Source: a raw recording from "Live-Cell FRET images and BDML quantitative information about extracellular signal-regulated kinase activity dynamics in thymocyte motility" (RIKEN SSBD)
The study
The authors image T-lineage cells from Lck-EKAREV-NLS mice, which carry a nuclear FRET biosensor for ERK activity, in a lymph node, an explanted thymic lobe and thymic slices. In overlay experiments, sorted thymocytes, with or without the MEK inhibitor U0126, are seeded onto unlabelled C57BL/6 thymic slices.

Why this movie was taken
It is one of three listed recordings of inhibitor-treated CD4/CD8 double-positive thymocytes, to set beside no-inhibitor controls filmed on other dates. Cells had 10 µM U0126 for 15 min before seeding and were imaged in the cortex within 5 h. Green is CFP + FRET, magenta is red-channel autofluorescence, blue is probably collagen second harmonic (channel identities inferred). Labelled thymocytes are few, possibly dim, smooth green discs about 5-7 µm across. White or magenta bodies (dendritic cells according to the paper) and green specks or granular clusters are inferred to be host autofluorescence. Colour and brightness do not report ERK activity. Two-photon, 840 nm; maximum projection of 10 planes 3 µm apart, so cells can enter or leave in depth. 40 frames, about 33.1 s apart, 0 to 21.5 min; field 145 µm. Background subtracted, lightly smoothed, fixed contrast; drift is not corrected.

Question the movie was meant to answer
How, if at all, do MEK inhibitor-treated double-positive thymocytes move within the cortex of a thymic slice?

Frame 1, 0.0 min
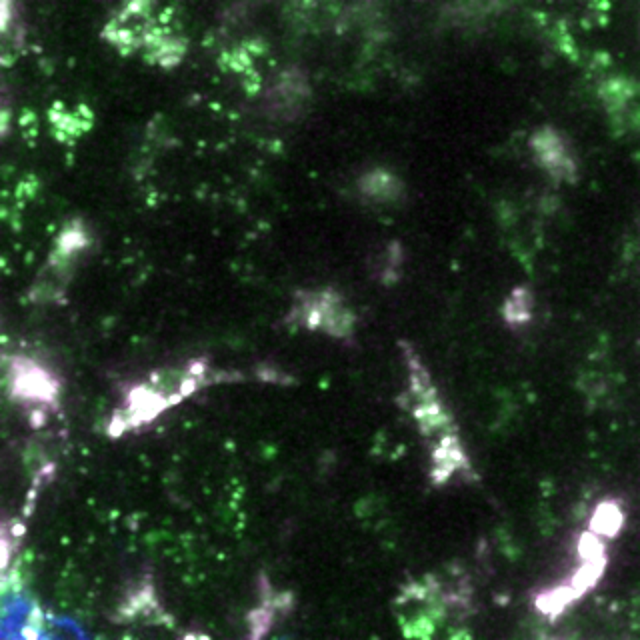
This is the thymic cortex, where double-positive thymocytes normally crawl among epithelial and myeloid cells, sampling self-peptide-MHC with their T-cell receptors. Receptor engagement signals through Ras, Raf and MEK to ERK, and in other work strong receptor ligands arrest cortical thymocytes within minutes (PMC3660248). U0126 blocks MEK, so the experiment asks how these cells move when ERK can no longer be activated normally. The actin machinery and chemokine receptors that drive crawling are not direct targets of the drug.

Most of what is visible belongs to the host. Autofluorescent cells, dendritic cells by the paper's account, lie stretched through the tissue, one tapering to a fine process with a hair-thin thread at its other end, and another trailing a long thin arm; their bright granules are probably lysosomal or lipofuscin-like material. Granule clusters mark other stromal or phagocytic cells, and a patch of probable collagen may belong to a septum, the capsule or a vessel wall. The unlabelled dark spaces are probably packed with host thymocytes.

The seeded cells are sparse, and none is obvious yet. A dim body about 4-5 µm wide below the tapering host cell is near the right size for a nucleus filled with biosensor, but it is slightly lobed and carries as much red-channel signal as the host's specks, so it is a weak candidate. One frame cannot show whether it is crawling or at rest.

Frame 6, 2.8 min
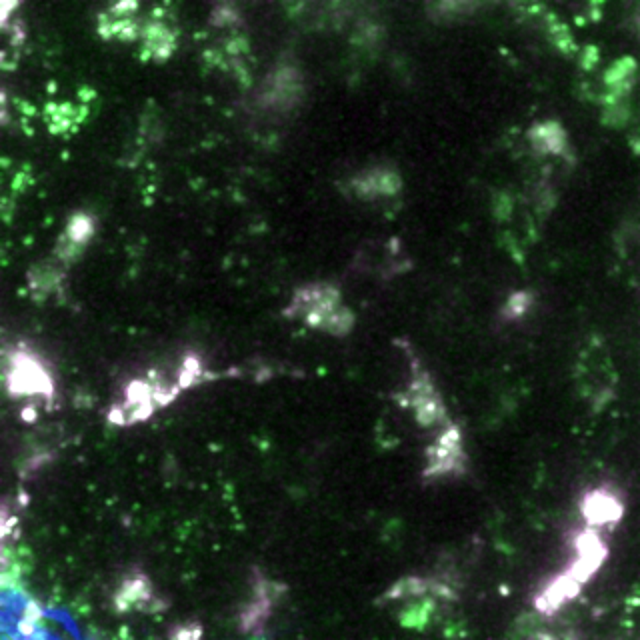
Host cells are remodelling while mostly holding their places, as expected of tissue-resident dendritic or phagocytic cells probing their surroundings. The tapering cell narrows at its middle, so its granules separate into upper and lower groups. The long-armed cell keeps its arm while its granules rearrange, and a small cell above the tapering one spreads a thin arch. Actin-driven protrusion and vesicle transport probably underlie these changes; only the seeded thymocytes were drug-treated beforehand.

The fastest mover is a small body that elongates beside the beaded process, then passes into the gap between two bright host cells, covering roughly 11 µm between 1.7 and 2.8 min. That pace suits a crawling cell, but its strong red-channel signal points to an autofluorescent host cell or fragment rather than a biosensor-filled nucleus.

A likelier thymocyte shows briefly in the speckled region below the long-armed cell: a patch 4-5 µm wide with little red-channel signal gathers from 0.6 min, is most compact at 1.7 min, turns ring-like at 2.2 min and is lost by 2.8 min. It hardly shifts before vanishing, as a cell passing through the imaged depth might, although host specks surround it. The dim body below the tapering cell slides down a few micrometres as it fades. The motility of treated thymocytes remains unresolved.

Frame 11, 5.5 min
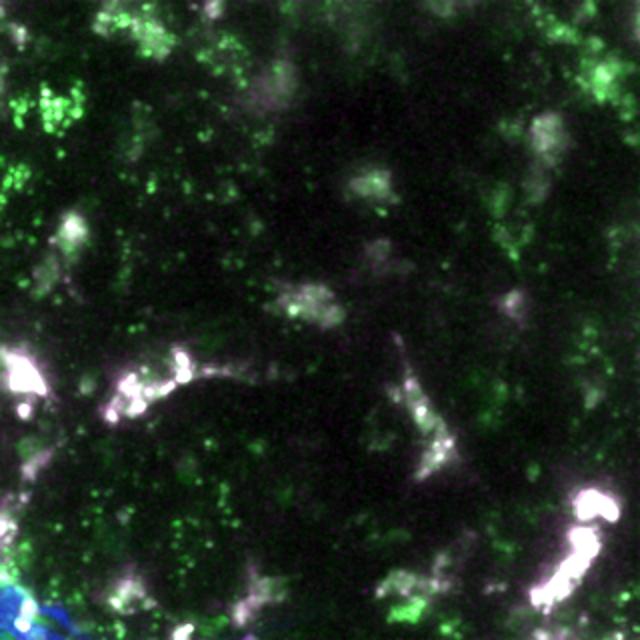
Host cells keep reshaping around largely fixed positions. The tapering cell slims, and its granules, which had separated into two groups, now form one narrow column, so the waist was a passing contraction or redistribution of contents rather than a split. The small cell above it draws its thin arch into a compact patch, while the outer beads of the long arm fade, through either granule transport or a change in depth. This looks like ordinary probing by resident myeloid cells.

The body that had entered the gap between the two bright host cells moves roughly 5 µm early on, then stays there. It fades and reappears as a dim body of about 4 µm, rounder and smoother than before. Its red-channel signal remains strong, as in the host cells, so its new shape does not make it a thymocyte nucleus; a small host cell or a cell fragment fits better. A second greyish, smooth body about 5 µm wide rounds up in the speckled region below the long-armed cell at 3.9-5.0 min and barely moves, and it has the same problem. Neither pause can therefore be read as an effect of MEK inhibition.

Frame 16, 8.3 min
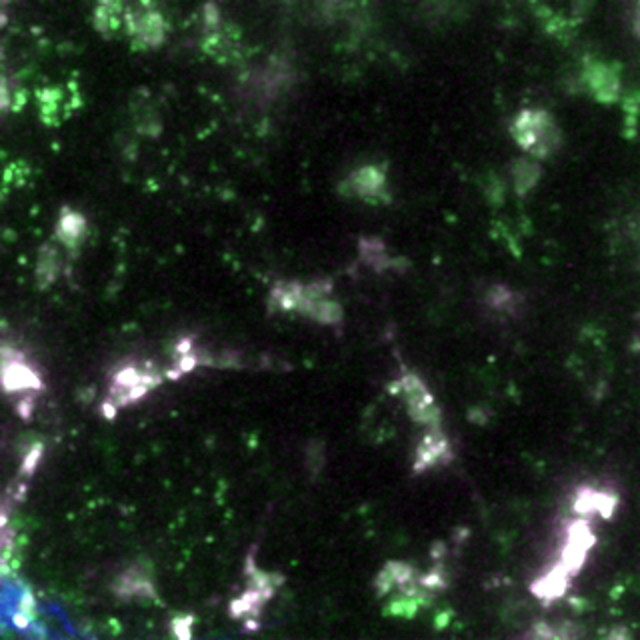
The resident myeloid cells keep probing the cortex from nearly fixed positions. The small cell above the tapering one turns star-shaped, and by the end one of its fine arms reaches toward the granular cell beside it. The tapering cell's hair-thin lower extension, present since the start, shows more clearly at 7.2-8.3 min, and a cell near the lower edge of the field brightens and raises a pointed process. Beside the probable collagen, a diffuse cell gathers into a compact rod within about two minutes. Actin-driven extension and retraction is the likely cause, though material moving in depth could contribute.

A small body appears against the flank of the tapering cell at 7.2 min, moves away roughly 5 µm in about a minute and rounds to about 4 µm by 8.3 min. It moves at a crawling pace, yet its strong red-channel signal suggests an autofluorescent host cell or a fragment.

The body in the gap between the two bright cells wanders a few micrometres, loosening into an irregular smear before rounding again, and is just as greyish. Below the beaded cell, very faint, smooth patches about 6 µm wide shift and fade; these could be labelled thymocytes crossing the imaged depth, but none can be followed reliably enough to judge the effect of MEK inhibition.

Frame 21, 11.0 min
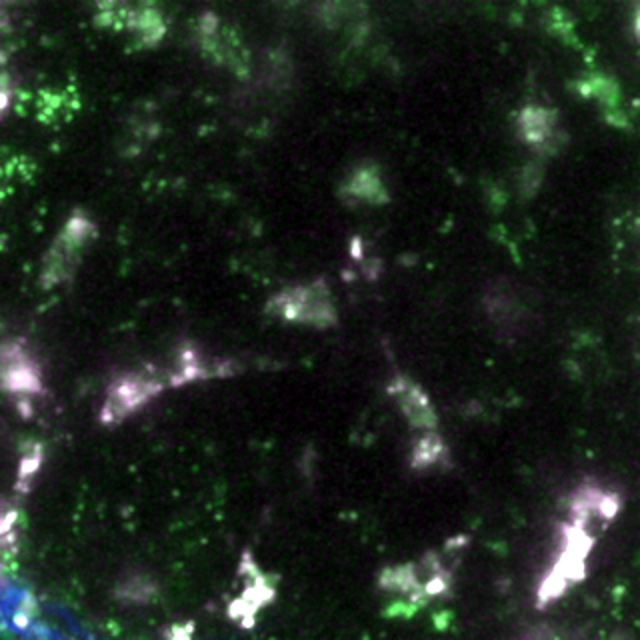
The clearest thymocyte candidate so far appears beside the host cells near the collagen: a smooth, dim body about 5-7 µm long, without granules and with little red-channel signal, as expected of a nucleus filled with biosensor. It lengthens, rounds to an oval by 9.4 min and becomes angular by 10.5 min, shifting only about 2 µm between frames. At 11.0 min its place is empty and a bright crescent of similar signal lies flattened along the neighbouring host cell, about 5 µm away. This is probably a treated cell jostling locally and then pressing against that neighbour, though host cytoplasm could form the crescent. A single short track cannot tie the slow phase to MEK inhibition.

The greyish body in the gap between the two bright cells fades after 9.4 min. The similar one that had left the flank of the tapering cell becomes compact and brightest at 8.8-9.9 min, slows almost to a stop and dims by 10.5 min; its red-channel signal still points to the host.

Host cells keep remodelling in place. The star-shaped cell draws in its arms and concentrates its contents into a bright rod and smaller clumps, mostly in the last minute. The long-armed cell's bright granules dim, while a rounded cell and its dim neighbour now look like one elongated cell, so they were probably parts of the same cell.

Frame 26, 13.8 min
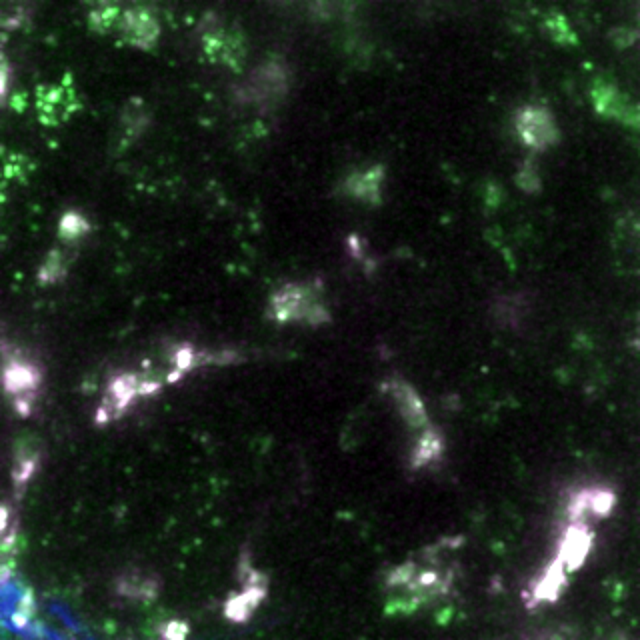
The resident myeloid cells are redistributing their contents while staying in place. The long-armed cell gathers two beads at the base of its arm into one large, bright cluster, mostly by 12.7 min, as its body granules sort into a chain; probably lysosome-like vesicles moving along microtubules. The cell at the lower edge draws its lobes into a compact mass, and the tapering cell loses its fine upper process. The former star-shaped cell's rod shrinks and dims.

The elongated cell I took to be one again looks like a bright rounded body and a dim partner, so one cell with a waist and two touching cells both remain possible.

Near the collagen, the crescent is gone by 11.6 min. A separate granule-free cap against a host cell, closer to the collagen, stays faint until 13.2 min and then brightens two- to threefold at 13.8 min; a treated thymocyte could be settling there, or host cytoplasm moving into depth.

A better thymocyte candidate appears beside a bright body at the lower edge. It is diffuse at 12.1 min, an even disc about 4-5 µm wide with little red-channel signal at 12.7 min, and less distinct by 13.2 min. The disc lasts one frame, so it may be a cell turning or crossing the imaged depth. A greyish body also shows again between the two bright host cells. No candidate crawls traceably here, so how MEK-inhibited thymocytes move remains unresolved.

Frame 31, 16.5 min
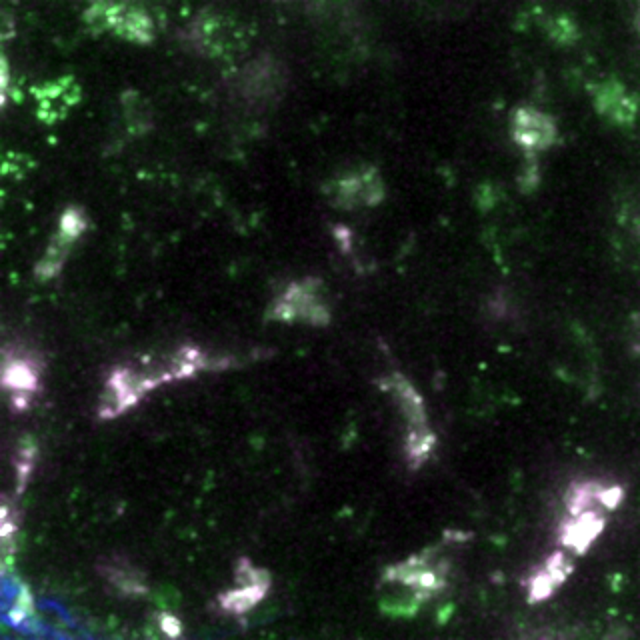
The resident myeloid cells continue to shift their contents from nearly fixed positions. The brightest elongated cell spreads its almost continuous bright material into separate blocks with gaps between them, probably vesicle compartments being moved apart as the cell stretches slightly. The long-armed cell disperses the large cluster at its arm base into smaller granules, so that gathering was reversible. The cell at the lower edge withdraws its upper process and broadens, while the tapering cell regrows a faint upper process, most clearly by the end, consistent with repeated probing.

The bright rounded body and its dim partner are now joined by continuous signal, favouring one cell with a waist over two touching cells.

The cap near the collagen dims and narrows after 14.4 min, weakening the case for a thymocyte in lasting contact. Beside the bright body at the lower edge, the smooth candidate seen as a disc earlier is probably still present: weak, changeable signal stays there from 13.8 min and spreads into a patch about 6 µm wide at 16.5 min. If this is one treated thymocyte, it is staying in one neighbourhood while changing shape or depth, but host signal close by makes the link uncertain. A faint greyish ring, probably the body that had earlier moved away from the tapering cell, creeps roughly 5 µm alongside that cell's upper half; its red-channel signal still suggests a host cell.

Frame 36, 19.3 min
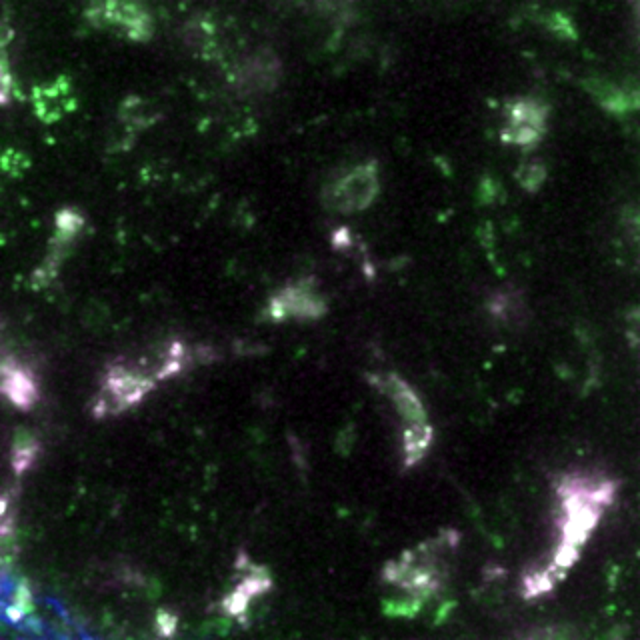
The resident cells keep reshaping in place, and several earlier changes reverse. The brightest elongated cell draws its separate blocks back into a nearly continuous column, mostly after 17.6 min, so its compartments were probably regrouping rather than separating for good. The long-armed cell spreads granules through its body as its arm dims and breaks up, while the tapering cell's hair-thin lower extension shows most clearly at the end, running to a short chain of granules.

The granular cell above the former star-shaped cell now has a bright rim around a dark interior roughly 5 µm wide. This could be its unlabelled nucleus, a vacuole, or an unlabelled thymocyte being wrapped or engulfed. Thymic phagocytes engulf dying thymocytes in slices, often before the cells look dead (PMC3660248), but no uptake is visible here. Another host cell's stalk-like extension rounds into a small ring.

The smooth thymocyte candidate at the lower edge stretches at 17.1-17.6 min, rounds into an even body with little red-channel signal at 18.2 min, and remains there, dimmer, at 19.3 min. Corrected for tissue drift it shifts only about 3 µm in this interval, so if it is a treated thymocyte it is reshaping with little net travel. A second smooth patch appears beneath the neighbouring lower-edge cell from 18.2 min; it could be another thymocyte or host cytoplasm. Neither identity is secure, and no effect can be assigned to MEK inhibition.

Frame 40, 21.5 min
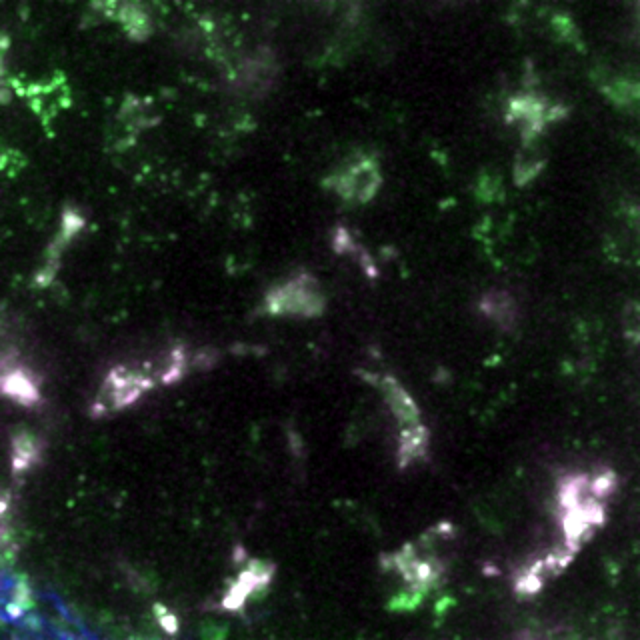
The resident myeloid cells go on probing from fixed positions. The brightest elongated cell thins its lower half into a narrow beaded strand ending in a bright clump, mainly after 20.4 min, while its broad upper end separates off a bright knob, so the regrouping of its contents was again temporary. The cell whose stalk had rounded into a ring becomes star-shaped by 20.9-21.5 min, probably through actin-driven protrusion, as the ring distorts. The tapering cell's lower thread fades within a frame, while its upper process extends.

The granular cell keeps a dark, slightly narrowed interior inside its rim, and nothing is seen entering it; its own nucleus or a vacuole remains as plausible as engulfment.

Between the tapering and brightest cells, a streak about 7 µm long at 20.9 min lies along the path of that thread, where a chain of granules was already present, and blurs by 21.5 min. It is more likely host granules lining up or shifting in depth than a passing thymocyte.

The two smooth candidates at the lower edge persist: the first stays dim beside the bright body, and the second forms a patch about 6 µm wide at the border of the field. Both are poor in red-channel signal and neither travels far, but both adjoin host cells. The recording ends with no securely identified, traceable treated thymocyte. It therefore shows neither arrest nor free crawling under MEK inhibition; that needs tracks from confirmed labelled cells and matched controls.

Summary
Double-positive thymocytes normally crawl through the cortex, using actin-driven motility to sample self-peptide-MHC; speeds of 6-8 µm/min are reported before selection (PMC4528182). Receptor engagement activates ERK through MEK, which U0126 blocks. The drug was given to the seeded cells, but the movie is dominated by untreated host cells, dendritic cells by the paper's account.

These residents keep their places apart from roughly 5-7 µm of shared tissue drift, while reshaping throughout. The tapering cell narrows at its waist by 2.8 min, slims by 5.5 min and is curved by 16.5-21.5 min. The long-armed cell gathers granules at its arm base by 13.8 min, then disperses them by 16.5 min. The brightest cell's contents separate by 16.5 min, regroup by 19.3 min and form a beaded strand by 21.5 min. A neighbour becomes star-shaped at 20.9-21.5 min. Actin protrusion and vesicle transport probably drive these changes, although depth shifts may contribute, and the whole field loses about a third of its signal, so slow fading is not evidence of biology. Possible thymocytes appear only as faint, smooth bodies, most of them briefly.

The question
This movie does not answer the question. In a companion slice of treated cells, bright, even nuclei with almost no red-channel signal are easy to find; no comparable cell can be followed here. The two most mobile small bodies, one covering about 11 µm at 1.7-2.8 min and then staying between two host cells, the other leaving the tapering cell's flank at 7.2 min and slowing by 9.9 min, carry strong red-channel signal and are probably host cells or fragments. Candidates with little red-channel signal are a patch at 0.6-2.2 min that hardly shifts, a body near the collagen at about 8.8-10.5 min that moves some 2 µm per frame and may then flatten against a host cell, and smooth signal at the lower edge from 12.1 min to the end, which changes shape with little net travel. Host granules can look similar, and host cells adjoin several of them. These hints fit local jostling, pausing or movement in depth. They establish no speed, arrest or confinement, and without matched controls no behaviour can be attributed to MEK inhibition. Host-cell reshaping is not evidence about treated thymocytes.

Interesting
1. Resident cells repeatedly cluster and disperse their autofluorescent granules within minutes. This could be lysosome traffic linked to processing engulfed material. The regrouping is fairly sure; its cause is not. Label lysosomes in slices, image in three dimensions, and perturb microtubules or actin separately.

2. The granular cell above the former star-shaped cell shows a bright rim around a dark interior at 19.3-21.5 min. It could be a nucleus, a vacuole or an enclosed unlabelled thymocyte. I have low confidence in engulfment, since no entry is seen. Label nuclei, host membranes and dying thymocytes, and follow full z-stacks.

3. Near the lower edge, a granular compartment emitting mainly in CFP + FRET stays beneath a cell that also has red-channel signal, from 0.0 to 21.5 min. This could be two cell types in lasting contact, or one cell with two vesicle populations. The association in projection is fairly sure; contact is not. Membrane labelling, emission spectra, and macrophage, dendritic and epithelial markers would distinguish these.

